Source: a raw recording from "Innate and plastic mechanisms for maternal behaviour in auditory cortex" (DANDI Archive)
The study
Mouse pups away from the nest emit ultrasonic distress calls, and virgin females can learn to retrieve them while co-housed with a mother and litter. The authors imaged calcium in excitatory or inhibitory neurons of female auditory cortex during tones, pup calls and calls morphed in tempo, to ask how much sensitivity to calls is innate and how experience and oxytocin shape it.

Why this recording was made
It is one of many, not chosen for what it shows, and may be uneventful. NV60 is a C57BL/6 virgin co-housed while slowed calls were played, imaged in vivo 24 h after she first retrieved pups. Calls with altered intervals between syllables were played; sound times are not stored. The single grey two-photon panel shows a calcium indicator (type not recorded) in excitatory neurons; a cell brightens as calcium rises with firing. The clip is raw frames 293-526 of 980, at about 3.9 frames per s (58.62 s), smoothed over 5 frames (1.3 s) and 1.1 px, so brief events are blurred. Contrast is fixed; motion and bleaching are uncorrected; fine flicker is photon noise. Scale and orientation are unknown.

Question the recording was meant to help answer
Do excitatory neurons in this female's auditory cortex respond to pup calls of altered tempo, and which ones?

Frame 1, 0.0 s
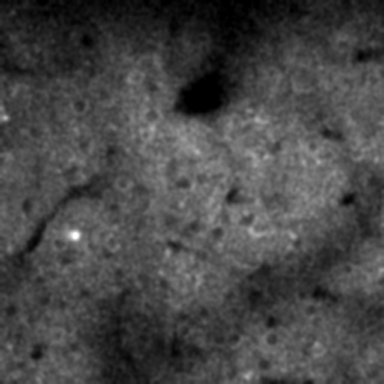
Excitatory neurons of this virgin female's auditory cortex sit in a dense felt of dendrites and axons, and most are near rest or firing sparsely. Several somata appear as faint rings around dark centres, the pattern expected when the calcium indicator fills the cytoplasm but stays out of the nucleus, and none of these rings stands far above the surrounding neuropil. The neuropil glow pools calcium and resting indicator from many fine processes. Blood carries no indicator, so vessels appear as voids: a large one, probably a surface or penetrating vessel shading the tissue around it, and a thin, capillary-like branch. Some small dark spots may be unlabelled cells or vessels in cross-section.

When sound drives these neurons, spikes open voltage-gated calcium channels and the soma brightens, then fades over about a second or more as calcium is pumped out. Excitation is normally held in check by local inhibitory neurons, which are not labelled here. The experiment asks which cells respond to pup calls with altered syllable intervals, a day after she began retrieving.

One compact body beside the thin vessel is already very bright. It could be a firing cell, an indicator-overfilled or unhealthy cell, or autofluorescent material; only its change over time can separate these.

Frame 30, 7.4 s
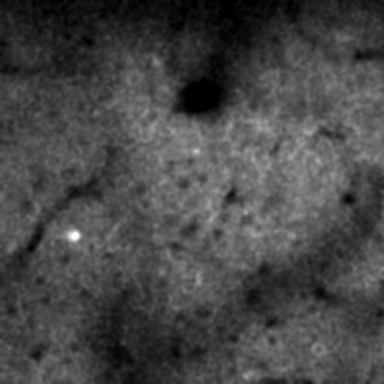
The excitatory population stays near its resting level for almost seven seconds, and then one neuron begins to fire. From about 6.9 s a ring-shaped soma right of the large vessel, beside a short capillary segment, brightens together with a thin process, probably a dendrite, and it is clearly above the neuropil by 7.4 s. The neuropil around it brightens too, by nearly a tenth, so nearby axons and dendrites are probably active at the same time. Shared local input could do this, but without sound times it cannot be called a response to a pup call.

The vessels and resting rings hold their places, with only fine photon noise on their outlines, so the tissue is steady and the rise is better explained by calcium than by a change of focus. A small bright spot at the left edge fades within the first second, which fits the tail of an earlier calcium rise.

The compact body by the thin vessel stays bright throughout. That argues against a single brief transient and favours an overfilled cell or autofluorescent material, though sustained firing or a saturated display remains possible.

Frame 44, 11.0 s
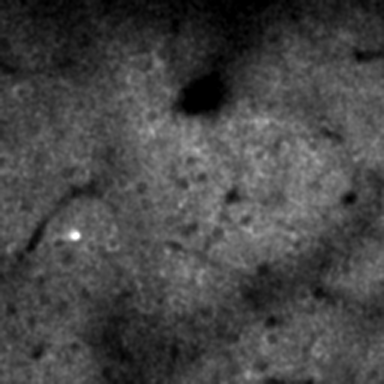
The ring-shaped soma right of the large vessel completes a brief burst of firing, the first clear somatic calcium transient of the clip. It peaks at about 7.9 s with a thin process lit from it, falls steeply by 8.5 s and is back among its neighbours by about 9 s. A fast rise and a decay of well under a second, allowing for the smoothing, fit spike-driven calcium entry followed by clearance. The glow of the neuropil around it rises by about a tenth and settles more slowly, to within a few per cent of rest by 10 s. This suggests that inputs or neighbouring processes were active too, although some of that light could come from out-of-focus parts of the same cell.

The large vessel keeps its size and shape, and the other resting rings stay in place, so tissue movement does not explain the event. A faint curved dark line near this soma at about 10 s is short-lived and close to the noise.

The compact body stays bright, and its centre is filled rather than dark. That adds weight to an overfilled or unhealthy cell, or autofluorescent material, though a saturated display could also hide a nucleus.

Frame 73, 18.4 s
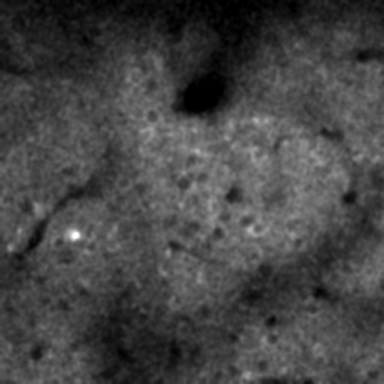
A spindle-shaped body with a tapering process, an excitatory neuron or a stretch of its dendrite, probably fires a brief burst here. In the tissue right of the large vessel it is absent at 13.8 s, bright from 14.6 s, brightest at 15.1-15.4 s and nearly gone by 16.6 s. A compact spot near the right edge rises in step with it and fades slightly sooner. A fast rise and a slower fall fit spike-driven calcium entry followed by clearance, although the smoothing blurs the timing.

The vessels, dark nuclei and surrounding rings hold still through the rise, so a shift in depth is unlikely to have brought the two structures into view. Their shared onset suggests either one neuron cut twice by the imaging plane or two neurons with a common input; no join between them is resolved. A small spot beside the thin vessel rises about half a second earlier, peaking near 14.6 s, and may be another active process.

Without sound times, none of these can be called a pup-call response. Most other neurons stay near rest.

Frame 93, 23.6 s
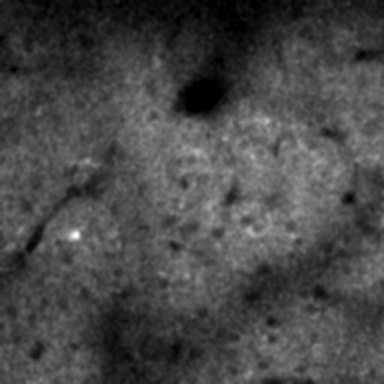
The excitatory population stays near rest in a steady slice of tissue, with only small processes becoming active. Two small bright spots on the far side of the thin vessel rise together at about 19 s and fade within a second; one of them rises again near 23 s. That spot had also risen at 14.6 s. Repeated brief rises at a fixed place fit intermittent calcium entry in a dendrite or axon, while the nearby vessels show no matching change.

No cell body shows a clear rise followed by a decay. The ring-shaped somata and capillary segments vary from moment to moment only within photon noise, so they give no evidence that the brain has changed depth.

At 23.6 s a small curved structure begins to brighten by the thin vessel's upper end. With its surroundings steady, this is probably an early calcium rise in a process or small cell rather than a rim sliding into focus.

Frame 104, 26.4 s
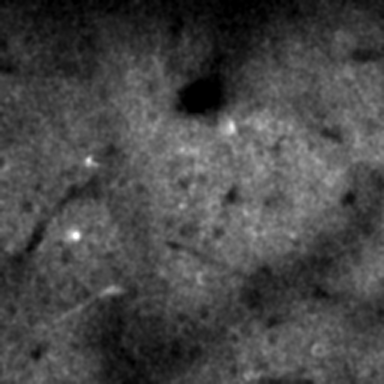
Several excitatory neurons' dendrites or small cell bodies become active one after another here, the busiest stretch so far. The structure by the thin vessel's upper end becomes a compact spot with a short branch by about 24.5 s and then stays bright, so its calcium is held up rather than cleared. A long, thin process right of the large vessel, probably a dendrite, lights up at about 23.8-24.8 s and is gone by 25.1 s, and a small spot in the central tissue rises modestly with it. Below the compact bright body, a thick-ended process with a long tail brightens slowly from 24 s through 26.4 s. A compact spot beside the large vessel appears only at 26.1-26.4 s.

The vessels and cell outlines hold steady until about 26 s, so calcium entry explains the earlier rises better than focus. The neuropil right of the large vessel also brightens by several per cent, so input to this region may have increased. The staggered onsets look less like one shared drive, but without sound times a call response cannot be assigned.

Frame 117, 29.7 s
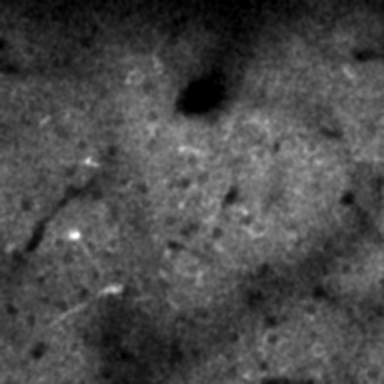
At least two excitatory neurons or their processes probably fire briefly here. The spot beside the large vessel peaks at about 26.9 s and is nearly gone by 28 s. In the tissue at lower centre, a ring-shaped soma with a thin process lights up at 26.6-26.9 s, peaks near 27.1 s and is mostly gone by 28.2 s, while a neighbouring ring stays unchanged. The tissue jolts very slightly at about 26.6 s, for roughly a quarter of a second, and then returns. Both signals fade gradually after it has settled, which favours spike-driven calcium. The movement and the firing may share a cause, such as a small body movement, but no call can be assigned.

The thick-ended process below the compact bright body dims by 28.2 s and rises again by 29.7 s at the same place and in the same shape. With the vessels steady, a second burst is likelier than a return to focus. The neuropil over much of the field brightens by roughly 3-8 per cent at the same time, suggesting a wider increase in activity. A fine process now lies in line with the compact body, which makes a cell likelier than autofluorescent debris.

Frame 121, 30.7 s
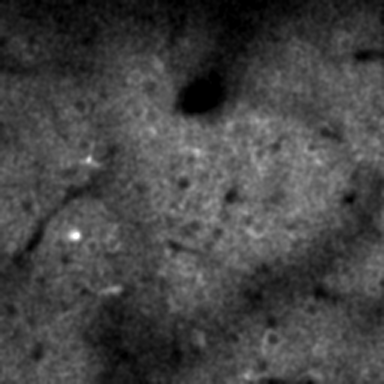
The thick-ended process below the compact bright body dims together with its long thin tail from 29.9 to 30.7 s, as expected when calcium is cleared after a burst. It keeps its place and shape, and the vessels do not shift with it. The fine process near the compact body and a short one farther right also fade.

The diffuse glow of the neuropil falls over the same second, from several per cent above its usual level to slightly below it. This fits the end of a period of raised activity, although a small change in how much light is collected could also lower the whole field.

The branched spot by the thin vessel's upper end remains bright, so its calcium has now been high for about seven seconds. The compact body barely changes while its neighbours come and go, but it saturates the display, so modest calcium changes in it could be hidden. No cell body starts a convincing new transient.

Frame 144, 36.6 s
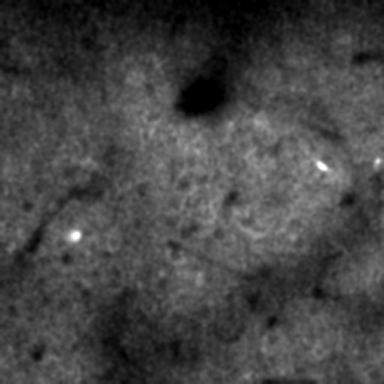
The spindle-shaped structure and the compact spot near the right edge, which fired together at 14.8 s, light up again at 36.3-36.6 s, most likely in another burst of firing. This time the tissue itself jolts as they rise: fine cell outlines blur and the vessels shift slightly. Movement could exaggerate the change, but the same pair brightened at 14.8 s while the tissue was still, so a new depth is not needed to reveal them. Movement-related input, or a sound that drives both the cells and a small movement, could explain the coincidence.

The branched spot by the thin vessel's upper end, bright since about 24 s, fades from 35.6 s and has nearly vanished by 36.6 s. A calcium signal held for about 12 s suggests repeated firing or slow clearance in that process.

From 30.7 to 35.6 s the population stayed near rest. The thick-ended process faded gradually by about 34 s. The compact body again barely changes.

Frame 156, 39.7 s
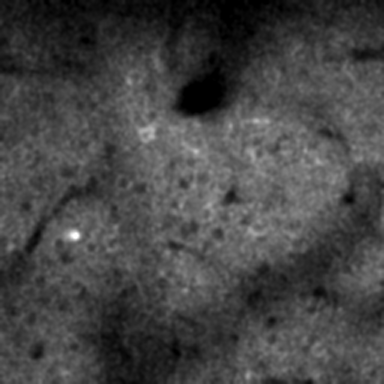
The spindle-shaped structure finishes a calcium transient as the tissue settles back into place. It is brightest at about 37.1-37.6 s and declines steadily to a thin streak by 38.4 s, merging into the neuropil by about 39 s; the right-edge spot is lost by 38 s. The fine outlines of cells and vessels are already back to normal by 37.9 s, while the spindle is still clearly bright. That delay fits calcium clearance after a burst better than a structure passing through the imaging plane.

The branched spot by the thin vessel's upper end does not return once the tissue has settled, so its calcium has really fallen rather than the process having moved out of view.

A ring-shaped soma below and left of the large vessel emerges at about 38.9 s and is clearly above the neuropil by 39.7 s. The vessels and dark nuclei around it hold still, so this is probably early calcium entry from a few spikes. The remaining neurons stay near rest.

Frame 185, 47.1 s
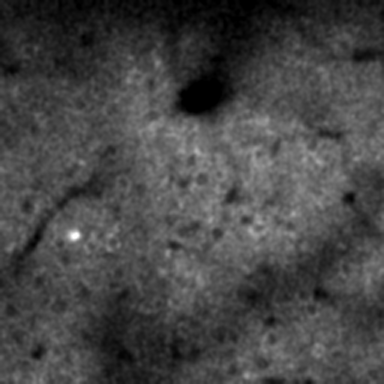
One excitatory neuron fires a strong burst here, the clearest transient in an ordinary ring-shaped soma so far. The soma below and left of the large vessel, weakly bright since 39 s, jumps at 40.2 s and by 41.0 s is filled and far above the neuropil, with a thin process, probably a dendrite, lit from it. It then falls fast, is faint by 42.2 s and fades out over the next few seconds. Nearby vessels and dark nuclei do not move, so the steep rise and decay fit a burst of spikes followed by calcium clearance.

A short process to its right, dark at 41.0 s, starts to brighten at 41.2 s and peaks near 42.2 s, about a second after the soma. It declines more slowly, through 43.5 and 44.5 s, and is almost gone by 45.8 s. It may be a neighbour's dendrite firing later, or a branch of the same cell with its own delayed calcium entry; no join is resolved, and the stillness of the tissue argues against a change of focus.

Most other neurons stay near rest, so activity is sparse, and without sound times it cannot be tied to a call.

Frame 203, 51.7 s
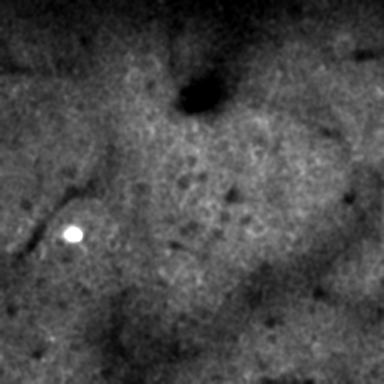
The compact bright body beside the thin vessel undergoes a calcium rise here, showing that it is a living, active neuron. It holds steady from 47.1 to about 50.5 s, brightens from 50.9 s, and by 51.7 s looks about twice as wide. The cell itself need not have swelled: its dimmer margins have risen enough to saturate the display. A burst of spikes could produce this rise within about a second.

The surrounding vessels, dark nuclei and rings keep their places and sharpness throughout the rise, so a change of depth does not explain it. A fine process leaving its lower edge becomes visible as the soma brightens, as expected if calcium also rises in a dendrite. Its constant brightness before now could mean an overfilled or unhealthy cell that can still fire; autofluorescent material alone would not change in this way.

The neuropil on this side of the field brightens by about 4 per cent at the same time, so some neighbours may share the drive. No other cell body shows a comparable rise.

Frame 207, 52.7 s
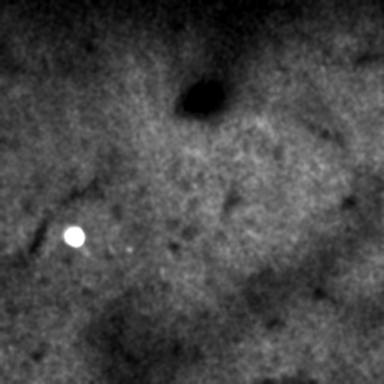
The compact neuron holds its raised calcium while the cortex begins to move. Its saturated area keeps growing a little to about 52.2 s, while the tissue is still in place, so the rise that began at 50.9 s is a real response and not a product of movement. From about 52.2 s fine outlines blur, the thin vessel breaks into two segments, and the rings and dark nuclei of the central tissue fade. Vessels and cells changing together show that the brain is shifting under the microscope.

The soma grows further and rounder by 52.7 s, and this last step may come partly from cutting it nearer its widest part. No decay is visible yet, so firing may be continuing, although saturation hides the true brightness. The fine process at its lower edge stays visible, which supports a neuron.

A small bright spot, probably a process in cross-section, appears to the right of the neuron only at 52.7 s; focus or firing could explain it. No other excitatory neuron shows a clear transient.

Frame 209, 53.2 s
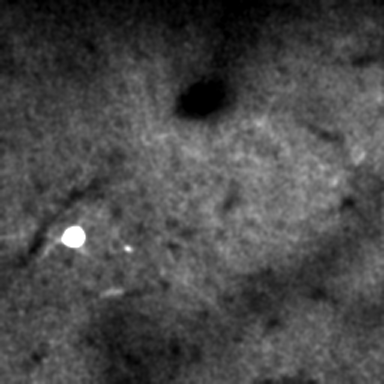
The compact neuron now shows at least two processes, probably dendrites, tapering away from its soma. At 52.7 s only the fine process at its lower edge showed; by 53.0 s a second leaves the opposite side toward the thin vessel, and by 53.2 s the soma is angular where they emerge. Its calcium had already risen before the tissue moved, so the dendrites are probably bright because the cell is firing, and visible because the brain's movement has carried them into the imaging plane.

The movement is close to its largest here: fine cell outlines over the whole field are blurred or replaced. The spot right of the soma brightens steeply over this half second. A short process below the neuron appears at 53.0 s and strengthens; it lies where the thick-ended process was active at about 26 and 30 s, so it may be firing again. A small ring and a spot near the right edge emerge by 53.2 s. Movement and firing cannot be separated for these while the plane is displaced; a decay that outlasts the movement would favour firing.

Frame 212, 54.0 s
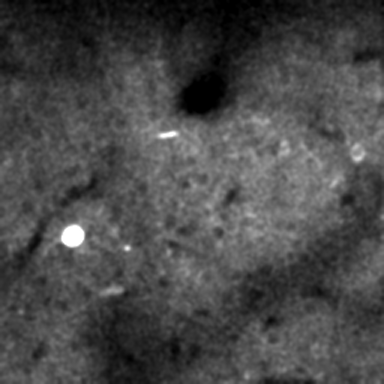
A short, straight process below and left of the large vessel, probably a dendrite of an excitatory neuron, brightens from just above the neuropil at 53.2 s to near saturation by 54.0 s. It has the same place and shape as the process that fired just after the nearby soma at about 42 s, when the tissue was still, so it is probably firing again. That soma stays dark this time, which favours either a different cell or a dendrite that can be active without it.

The tissue is moving back toward its usual position: dark nuclei sharpen in the central tissue and vessels regain their contrast. The small soma near the right edge becomes a bright ring around a dark nucleus as this happens; it was not visible before, so movement and firing both remain possible. The short process below the compact neuron peaks at about 53.8 s, while the spot right of the neuron is dimming by 54.0 s.

The compact neuron's two dendrites fade and its soma looks rounder, as expected when the plane slides off them, though it remains saturated. Several cells rising within a second could reflect shared input or a body movement; no call response can be assigned.

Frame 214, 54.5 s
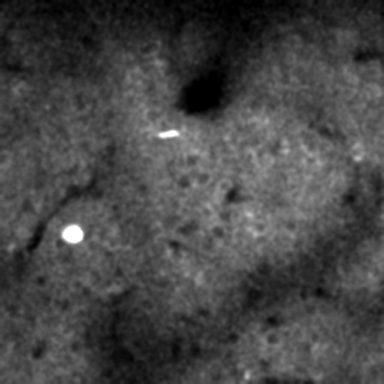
The cortex comes back to its usual depth, ending an excursion that began at about 52.2 s, and this separates the signals that depended on it from those that did not. The spot right of the compact neuron is gone by 54.5 s and the small ring near the right edge breaks into faint patches as the outlines of vessels and nuclei return, so focus may account for much of their brightness. The short process below the compact neuron also fades, but gradually, which fits calcium clearance.

The compact neuron's saturated soma shrinks from nearly round to a flattened oval. It returns only to about its size at 52 s, before the shift, and stays roughly three times its resting area. Movement therefore explains the extra enlargement at 53-54 s, while the calcium rise itself persists.

The straight process beside the large vessel stays near saturation at the same place and shape after the tissue has settled, which favours sustained calcium entry in a dendrite.

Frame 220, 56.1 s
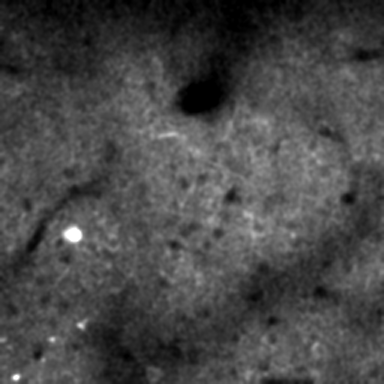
The straight process below and left of the large vessel completes a rise and fall that fits a burst of spikes followed by calcium clearance. It holds near saturation to about 55 s, then dims steadily to a faint line at the same place by 56.1 s, while the vessels around it stay put.

Several other structures become active as it fades. Well below the compact neuron, three small spots roughly in line brighten together from 54.8 s and peak at 55.8-56.1 s; they could be one dendrite weaving through the plane. A small bright structure in the central tissue, perhaps part of a soma, peaks at about 55 s, and a ring-shaped soma near the lower edge rises weakly by 56 s. The tissue is nearly steady, so shared activity explains this cluster better than focus, but it cannot be tied to a call.

The compact neuron's saturated soma continues to shrink, and its excess light falls by nearly half over these two seconds. With little movement to account for this, its calcium is probably being cleared or pumped out as firing stops.

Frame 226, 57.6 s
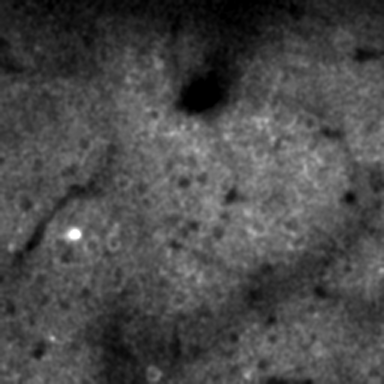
Excitatory neurons that were active a second or two earlier are clearing their calcium, while the neuropil grows brighter. The line of small spots well below the compact neuron dims from 56.1 s, with only one still visible at 57.6 s, and the straight process beside the large vessel is lost by about 57.1 s. The compact neuron's saturated area also shrinks steadily; its excess light falls to roughly half its 54.5 s level by about 56.5 s, a slow decay that fits the end of prolonged firing.

From about 56.8 s the neuropil brightens by roughly 4-6 per cent over most of the field, and several resting somata stand out more clearly as faint rings around dark nuclei. They keep their places, so this looks like a general rise in signal, perhaps from many active processes, rather than a new depth. Most rims barely exceed the neuropil. The ring-shaped soma near the lower edge is an exception: it begins to rise again from about 57.3 s, and so does the one small spot that remains, so local firing may be resuming there. No call can be assigned.

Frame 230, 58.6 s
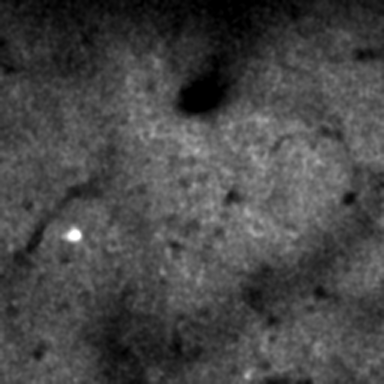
As the clip ends, two small sites of activity near the lower edge rise and fade while most excitatory neurons return to rest. The ring-shaped soma near the lower edge peaks at about 58 s and is dimming by 58.6 s. One small spot well below the compact neuron follows the same course. Both had also been active at about 56 s, so they may receive common input. The neuropil's general brightening subsides over the same second, and the faint resting rings become harder to see with it.

A thin, curved dark line, possibly a capillary, becomes visible right of the large vessel. The rest of the vessels show little change, so at most there is a slight late movement.

The compact neuron's decay levels off above its resting brightness, so its calcium has probably not yet fully cleared; the small fluctuations here are no larger than its usual noise.

Across the clip, the soma at 41.0 s and this neuron at 51 s give the strongest evidence of firing, with smaller transients in other somata and processes. Activity is sparse, and without sound times no cell can be called responsive to altered-tempo calls.

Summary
Excitatory neurons in auditory cortex take up calcium when they spike, so an active cell brightens quickly and fades over roughly a second or more. Through most of this minute the visible somata stay near rest as faint rings around dark nuclei. The tissue is steady for most of the clip. It moves briefly at about 26.6 s (very slightly), 36.5-37.5 s and 52.2-54 s; elsewhere, small changes in vessels and rings are mostly photon noise.

Brief transients therefore probably report firing in a small set of cells and processes. A ring-shaped soma right of the large vessel peaks at 7.9 s, one at lower centre near 27 s, and one below and left of the large vessel at 41.0 s; the last is the clearest ordinary soma. A spindle-shaped structure and a spot near the right edge rise together at 14.8 and 36.6 s. A branched process stays bright from about 24 to 36 s. The compact neuron, bright throughout, undergoes a strong calcium rise from 50.9 s, before the tissue moves. Movement exaggerates its size at 53-54 s, but after the tissue returns it is still about three times its resting area, and its excess light then halves in about 2 s. A cluster of small processes and cells is active from 53 to 58 s.

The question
This movie does not answer the question. It shows sparse, brief firing in several excitatory neurons and processes, sometimes clustered within a second or two (24-30 s and 51-58 s) and with local neuropil brightening of up to about a tenth. None can be linked to a call, because sound times are missing and repeated presentations cannot be aligned. Clustering could reflect calls, spontaneous activity or movement. The absence of a wide somatic response does not show insensitivity: in mice trained on a sound, only about 5% of layer 2/3 neurons burst to it [PMC7459331], and weak responses could be lost in smoothing and noise. Sound timestamps and many trials per tempo would be needed to identify responsive cells, with movement recorded alongside.

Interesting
1. The spindle and the right-edge spot rise together both times, once in still tissue and once during movement. In another recording of this same field they again rise together repeatedly, at least once without comparable movement. They may be two parts of one neuron or two neurons with common input; I am fairly confident that they report firing. Volumetric imaging with a static label would test for a join.

2. Each of the three brief tissue movements comes with new activity: the spot beside the large vessel at 26.6 s, the spindle pair at 36.6 s, and several structures at 53 s. In other mice, brief whisking twitches occur spontaneously or after sounds, and auditory cortical neurons can treat the two differently [PMC13326863]. Here the link is a guess from three events, and movement in depth can itself alter fluorescence in small structures [PMC7318612]. Filming the face and body with the sound times would separate call responses from movement responses.

3. The short process beside the 41.0 s soma peaks about a second after it, then fires again at 53-56 s in the same shape while that soma stays dark. It could be a neighbour's dendrite or a branch active partly independently. The compact neuron's constant brightness may mean overfilling, although it can still fire. Tracing sparsely labelled cells, without display saturation, would test both ideas.

